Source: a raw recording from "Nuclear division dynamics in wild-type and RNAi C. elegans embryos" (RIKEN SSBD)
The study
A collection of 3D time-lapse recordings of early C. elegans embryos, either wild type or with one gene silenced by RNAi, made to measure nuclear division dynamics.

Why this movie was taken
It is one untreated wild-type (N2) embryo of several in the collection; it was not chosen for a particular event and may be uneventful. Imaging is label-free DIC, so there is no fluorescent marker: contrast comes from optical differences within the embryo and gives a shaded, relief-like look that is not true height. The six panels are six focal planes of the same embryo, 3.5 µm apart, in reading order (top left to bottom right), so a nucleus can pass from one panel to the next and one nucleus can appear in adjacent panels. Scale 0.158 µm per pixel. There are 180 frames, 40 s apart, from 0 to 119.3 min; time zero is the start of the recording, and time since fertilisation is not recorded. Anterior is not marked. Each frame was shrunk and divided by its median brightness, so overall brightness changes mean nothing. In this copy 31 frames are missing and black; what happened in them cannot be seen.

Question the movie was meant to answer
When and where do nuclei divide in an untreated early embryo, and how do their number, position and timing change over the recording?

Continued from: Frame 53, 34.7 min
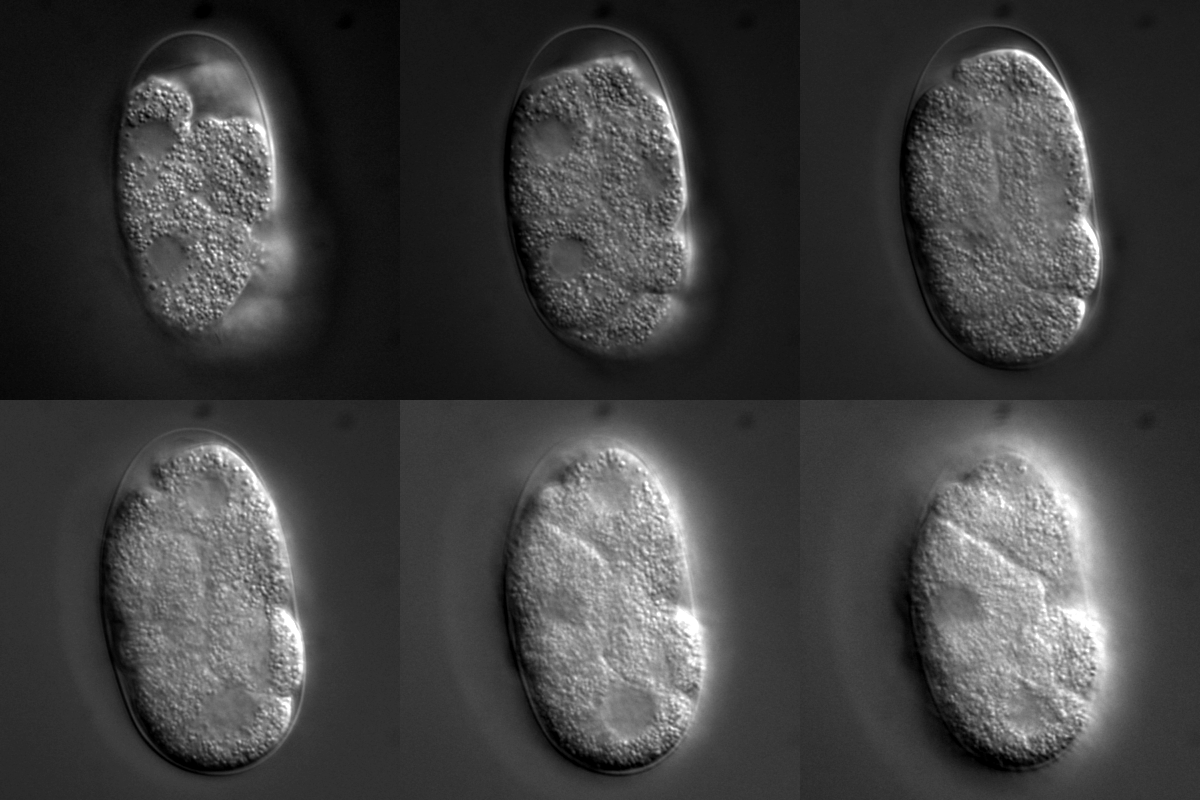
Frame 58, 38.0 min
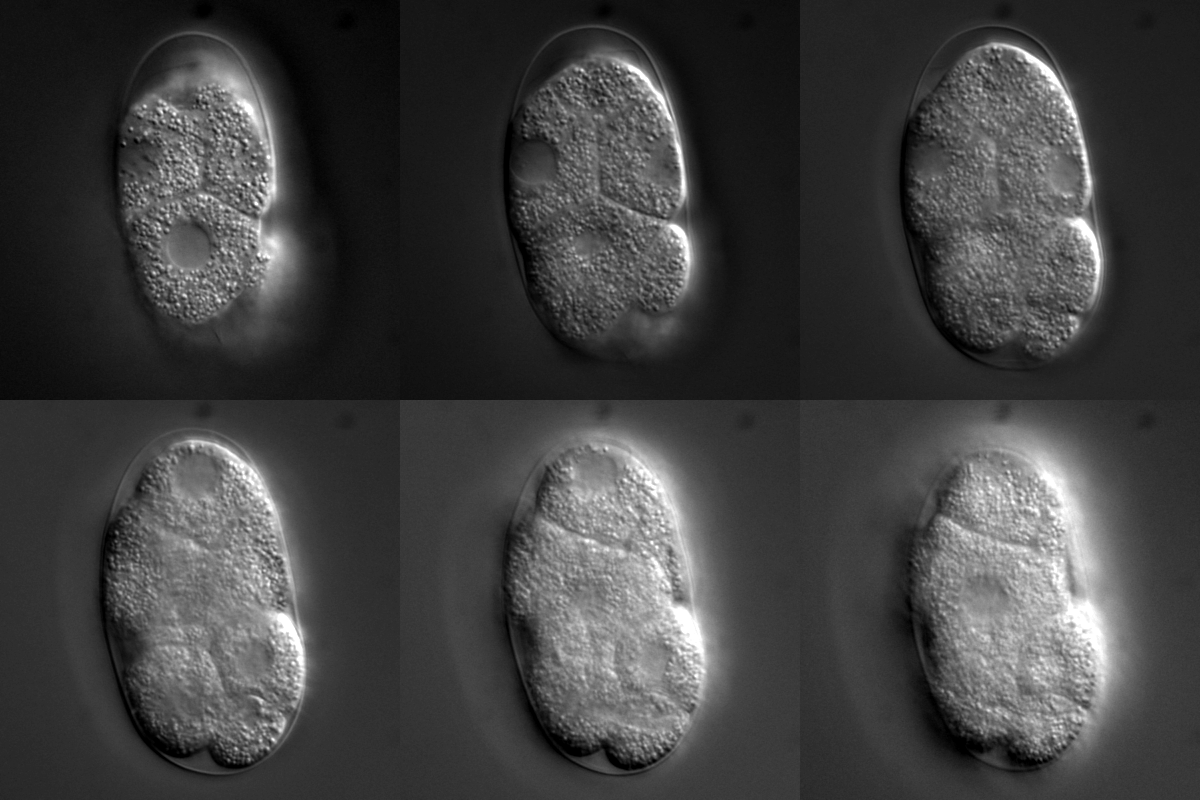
P2 enters mitosis and begins dividing, bringing the embryo toward eight cells. P2's nucleus fades at 35.3 min and is lost by 36.0; a granule-poor zone then spreads across the cell at 36.7, fitting anaphase. A furrow first indents the posterior pole at 37.3 and is deep across several planes by 38.0, about 2.7 min after EMS's. It separates C, on the dorsal side, from probable P3, ventral beside E; closure is not resolved. In other work, MES-1/SRC-1 signalling at the EMS/E contact reverses P2's polarity, keeping the germline daughter next to the gut precursor.

EMS now appears fully divided: a sharp border separates MS from E, and both rebuild nuclei, clear by 37.3 min, with MS's shallower.

The four AB cells remain in interphase. ABpr's nucleus enlarges, and ABpl's moves inward from the dorsal surface, probably through microtubule-based centring. The ABal-ABpl border swings toward transverse as ABar's anterior protrusion retracts, suggesting contacts are relaxing after skewed cytokinesis.

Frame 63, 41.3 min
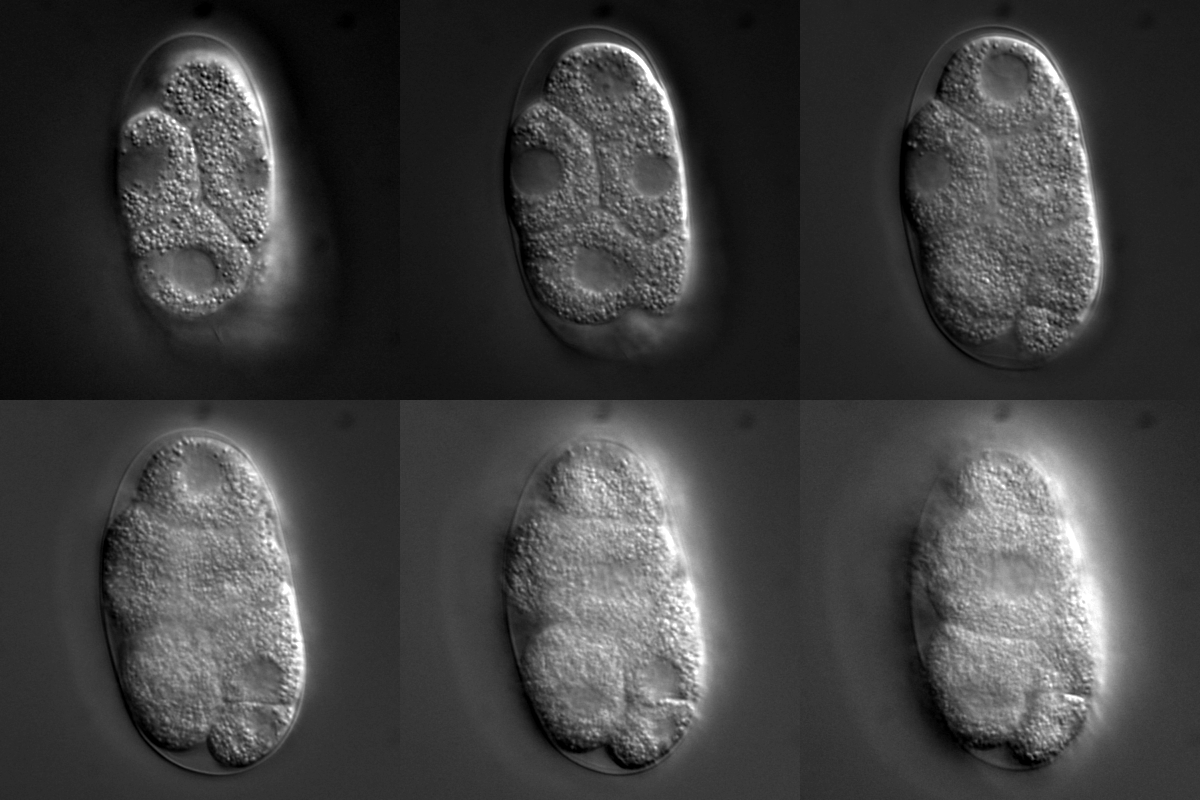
The embryo is now at eight cells, all between divisions, and it spends this interval rebuilding nuclei and repacking. By 40.0 min, a sharp border separates small P3, at the posterior-ventral pole, from E, while C rounds out dorsally, so P2's cytokinesis has probably finished, unseen between 38.0 and 40.0 min. Faint clearings in P3 and C probably mark re-forming nuclei, the last to return because P2 divided last. P3 stays beside E, consistent with the reversed germline polarity.

ABpr's nucleus swells, elongates and extends into the second plane, as expected when import continues while the DNA replicates. In other work, these early cycles have no detectable gap before S phase: replication starts in late telophase and itself promotes decondensation (PMC4521082). No AB nucleus has broken down.

The cells also shift against one another. The ventral notch between MS and E closes, ABal's nucleus rises to shallower planes, ABpl's moves slightly anterior and ventral, and ABar rounds up against ABal. Spreading adhesion and cortical tension probably drive this packing, and ABpl's shift may begin its known anterior-ventral migration.

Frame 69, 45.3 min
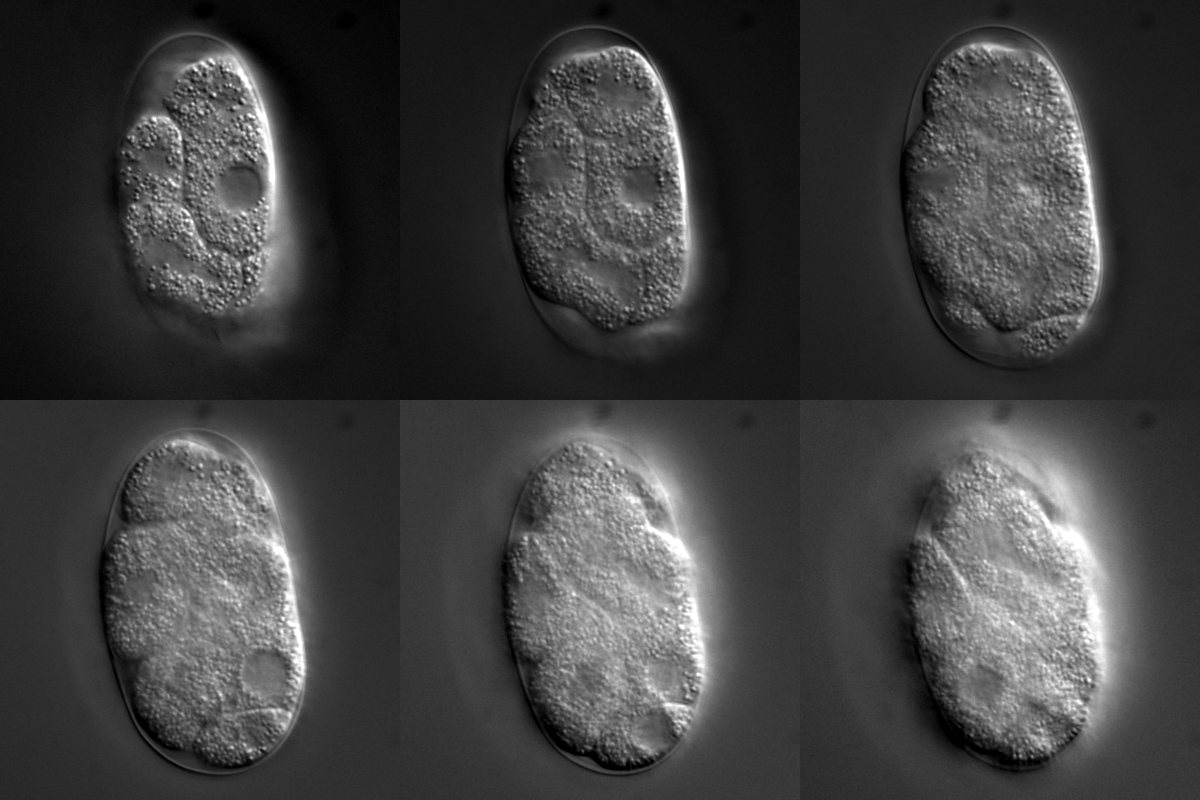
The four AB cells enter mitosis together, while MS, E, C and P3 stay in interphase. ABal, ABar, ABpr and ABpl still have nuclei at 43.3 min; these lose their edges from 44.0, as expected at envelope breakdown. ABpr's clearing becomes elongated and lobed by 44.7, probably tracing its spindle and poles. No new furrow is clearly complete, so eight cells remain. The AB lineage last reached this stage near 31 min, giving a cycle of about 14 min, similar to the one before.

MS, E and P3 keep distinct nuclei, and C's sharpens in the deepest plane. In other work, slower cycles in these lineages reflect smaller shares of cell-cycle activators, including CDC-25 and PLK-1, and fate-dependent control.

Between 44.7 and 45.3 min the AB cells reshape abruptly: ABal draws away from the anterior shell, deep ventral gaps open and a sharp oblique border appears on the deep dorsal side. Mitotic rounding and anaphase elongation probably drive this. P3 meanwhile flattens against its neighbours, closing much of its gap with C.

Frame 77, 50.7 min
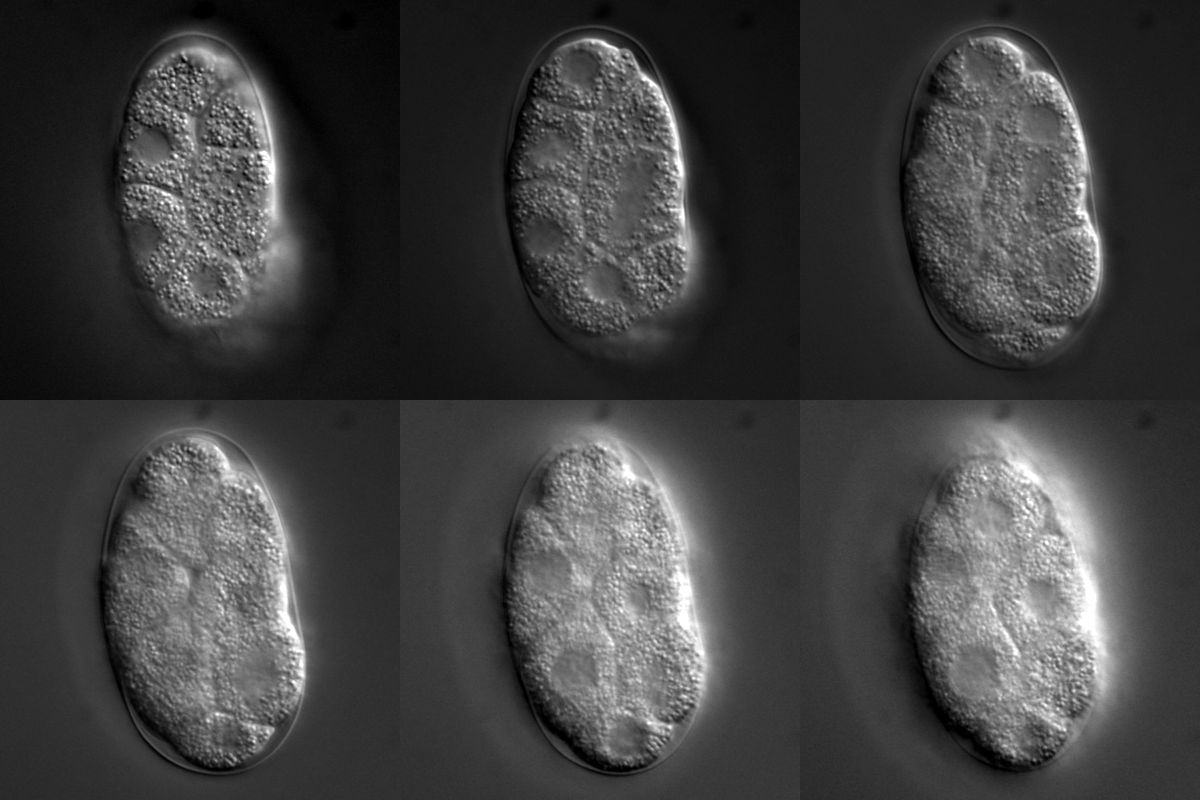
The four AB cells finish dividing, giving eight AB descendants and an embryo of about twelve cells. New borders and clefts partition the shallow dorsal cells and the anterior end by 46.0 min, and more anterior cells round apart by 47.3. By 50.7, eight granule-excluding nuclei can be placed across the shallow and deep planes, so envelopes have re-formed and are probably swelling by import. The daughters also flatten together, and the deep anterior-ventral gap largely closes, as expected when cortical tension falls and adhesion spreads after cytokinesis.

MS follows into mitosis. Its large nucleus stays distinct at 48.0, begins to soften at 49.3 and is replaced by 50.7 with an elongated clearing along the anterior-posterior axis, probably the spindle; no completed furrow is evident. That is about 16 min after EMS furrowed, slower than AB's 14. E's nucleus loses definition too and is probably near envelope breakdown. C and P3 keep clear nuclei, preserving the lineage order.

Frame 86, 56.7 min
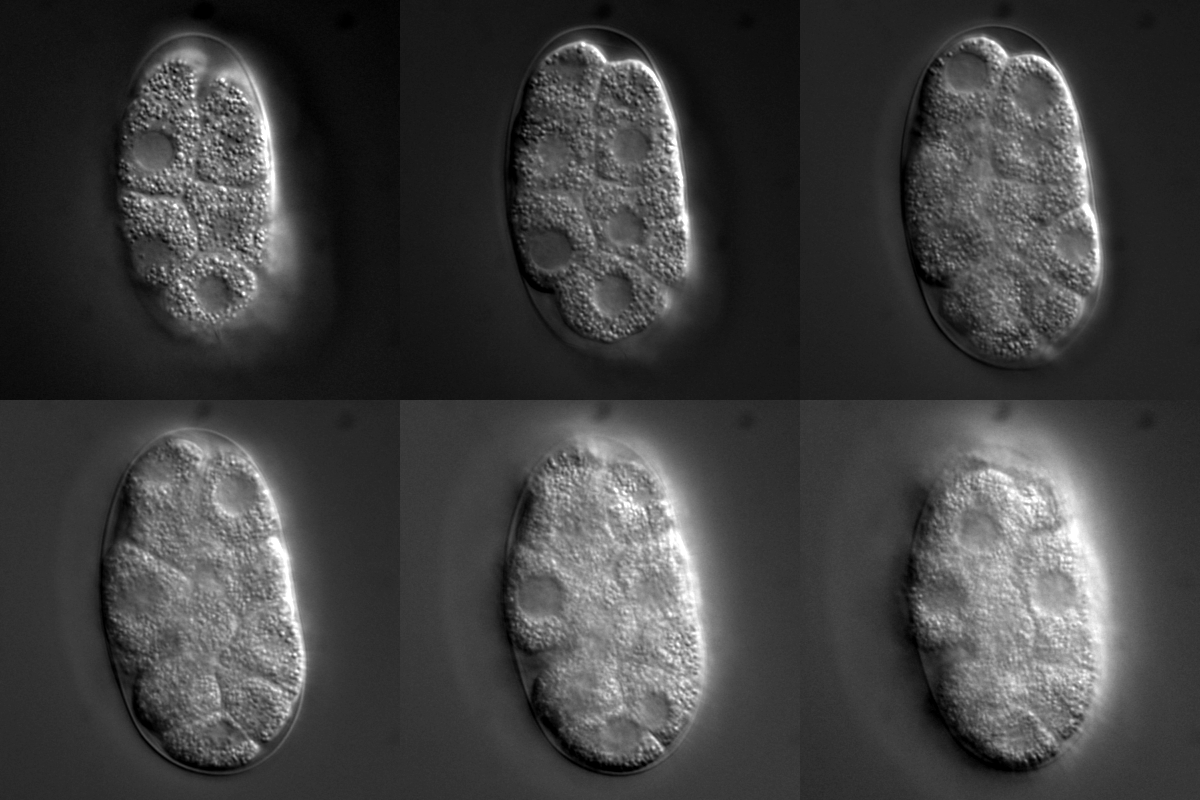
MS and E divide in quick succession, and C follows into mitosis, taking the embryo from about 12 cells to 14. A ventral cleft splits MS into anterior MSa and posterior MSp by 52.0 min, confirming that its elongated clearing was a spindle. A second cleft, nearer P3, divides E into Ea and Ep by 52.7, about 18 min after EMS furrowed. Rounded nuclei mark both MS daughters by 56.0-56.7, with Ea and Ep also rebuilding theirs. In other work, Ea and Ep found the gut and later lead gastrulation; both still lie ventrally here.

C keeps a large nucleus at 52.7 but has lost it by 56.0, leaving a diffuse granule-poor zone. Gaps open along its dorsal flank, probably through mitotic rounding; no completed furrow is resolved. P3 retains its nucleus, so the germline still divides last.

The eight AB nuclei enlarge and sharpen without breaking down, consistent with continued import during interphase, while the cleft between two anterior AB cells deepens.

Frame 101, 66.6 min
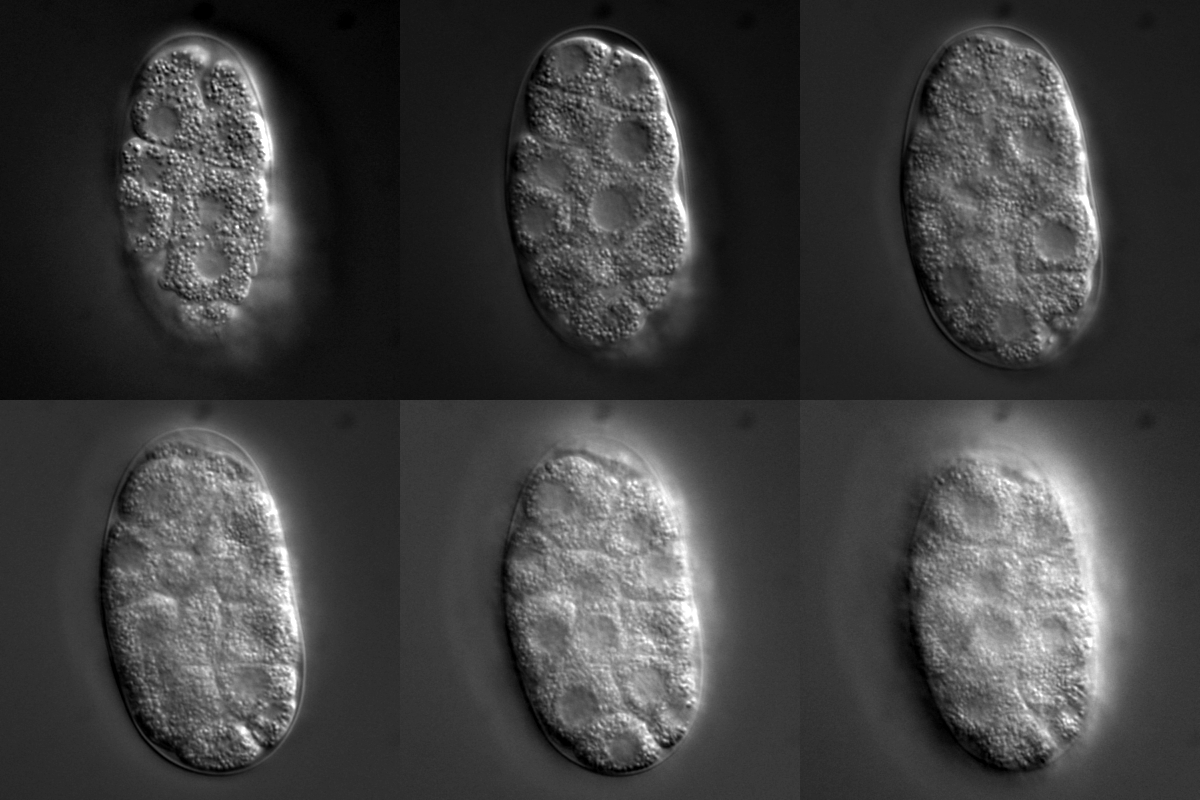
The eight AB cells divide together and P3 divides at almost the same time, bringing the embryo to about 24 cells. AB nuclei are still large at 58.7 min, but many have given way to diffuse or elongated clearings by 61.3. By 63.3, new borders cross the shallow and deep tissue, and the posterior-most shallow AB cell has budded a small rounded daughter at the pole. By 66.6, small granule-excluding nuclei have returned and the anterior cells fit together again, as expected when they relax and adhere after cytokinesis. AB mitosis comes about 17 min after the last round, against 14 before, so its cycle is lengthening.

C divides first: a sharp border isolates a rounded dorsal-posterior Cp by 57.3 min, about 20 min after P2 furrowed. Its sister P3 is slower. P3's nucleus blurs at 58.7 and is gone by 60.7, and at 62.7 a cleft splits it into larger D at the posterior pole and small P4 beside Ep, 25 min after P2's furrow. The germline cell therefore stays next to the gut precursor, as after P2's division.

MSa, MSp, Ea and Ep remain in interphase, and MSp's nucleus swells markedly, probably through continued import before mitosis. Ea still lies at the ventral surface, so ingression is not evident.

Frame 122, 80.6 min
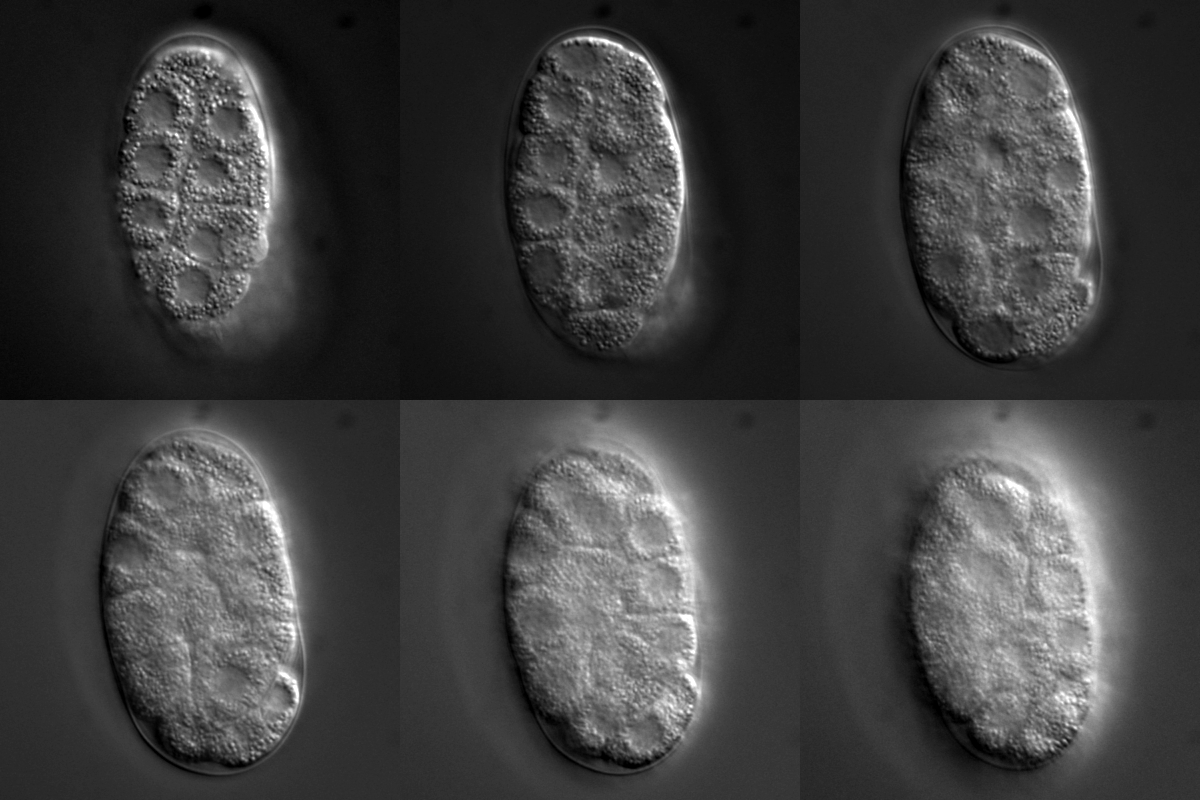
MSa and MSp divide while the AB cells refill their nuclei, and the C cells follow, taking the embryo from about 24 cells to 26 and then toward 28. The MS nuclei lose their edges by 71.3 min, leaving elongated clearings in the second plane, and ventral clefts cut both cells by 72.0-72.7. That is about 20 min after the previous MS division, so this cycle is lengthening too. By 80.6 min seven nuclei fill the shallowest plane: four belong to AB cells and three to MS daughters.

In the deep posterior tissue, the large Ca and Cp nuclei lose their edges at 78.7 min and are gone by 80.0, when a dorsal cleft begins to divide Cp, about 23 min after C divided. No AB nucleus has broken down, so AB is still in interphase.

The Ea and Ep nuclei shift about 3-4 µm inward from the ventral surface, mostly after 74 min. This is probably the start of gastrulation: in other work, these cells are the first to internalise, at the 26-cell stage (PMC3583717), as their apical surfaces contract and neighbours cover them. Apical constriction is not resolved, and nuclear centring could contribute.

The ventral cells in the deep planes sharpen into a closely packed row. The small rounded cell protruding at the posterior-ventral edge is P4.

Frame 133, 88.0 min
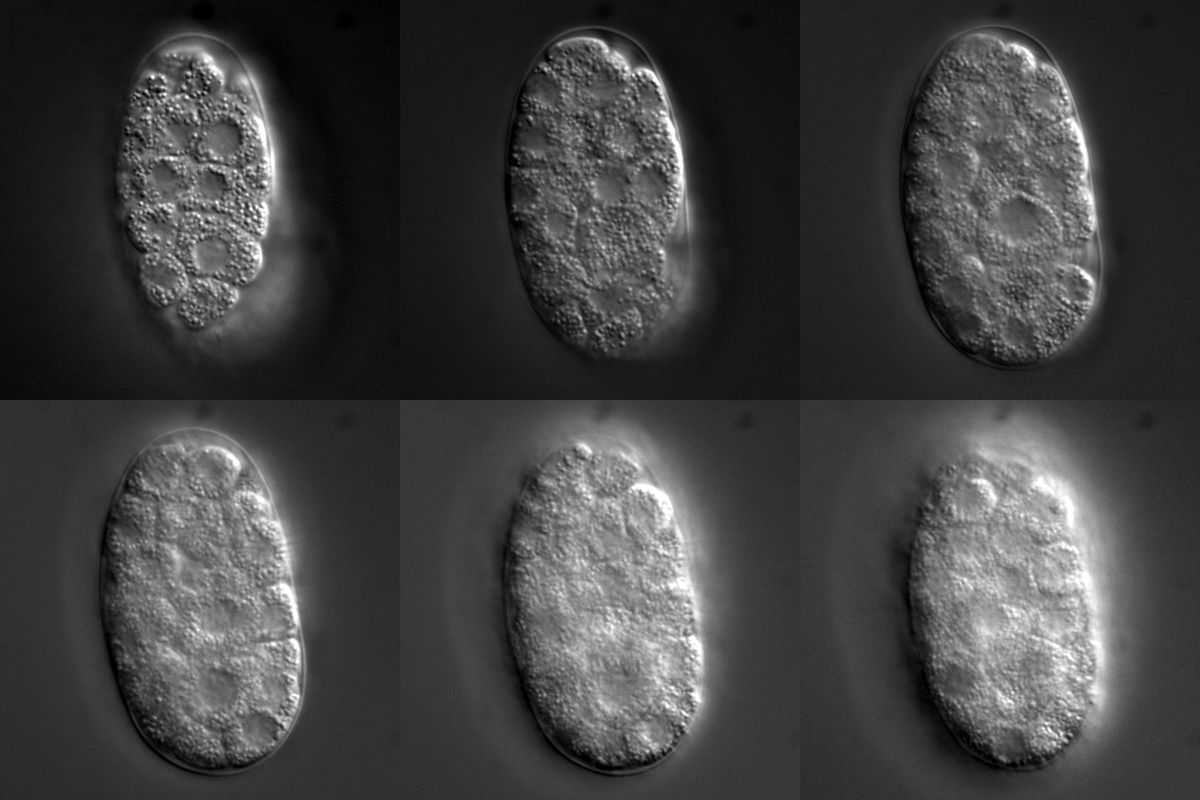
The AB lineage goes through its next mitotic round, roughly in step, and would take the embryo to about 44 cells if all 16 AB cells complete it. Most shallow AB nuclei still have envelopes at 84.0 min but dissolve between 84.7 and 86.7, the deep ventral ones by 86.6, and by 88.0 small, rounded cells crowd the anterior end. That is about 24 min after the last round, against 17 before, so the cycle keeps lengthening, consistent with shrinking cells and diluted maternal cell-cycle regulators.

Four large nuclei persist near the shallow ventral side among the dividing cells. They are the MS granddaughters of EMS's anterior daughter, still in interphase about 16 min after their birth, so MS runs out of step with AB. In the deep posterior tissue, Cp's two daughters have separated by 81.3 min, completing the C division that preceded this AB round.

Ea and Ep keep swollen nuclei, still undivided some 35 min after E furrowed, and these now lie 5-6 µm farther inside than at 66.6 min. Tissue separates the shallower one from the ventral surface, strengthening the case for gastrulation, although apical constriction is not resolved. In other work, these two cells are the first to gain a G2 phase (PMC9641140), which delays division while they ingress.

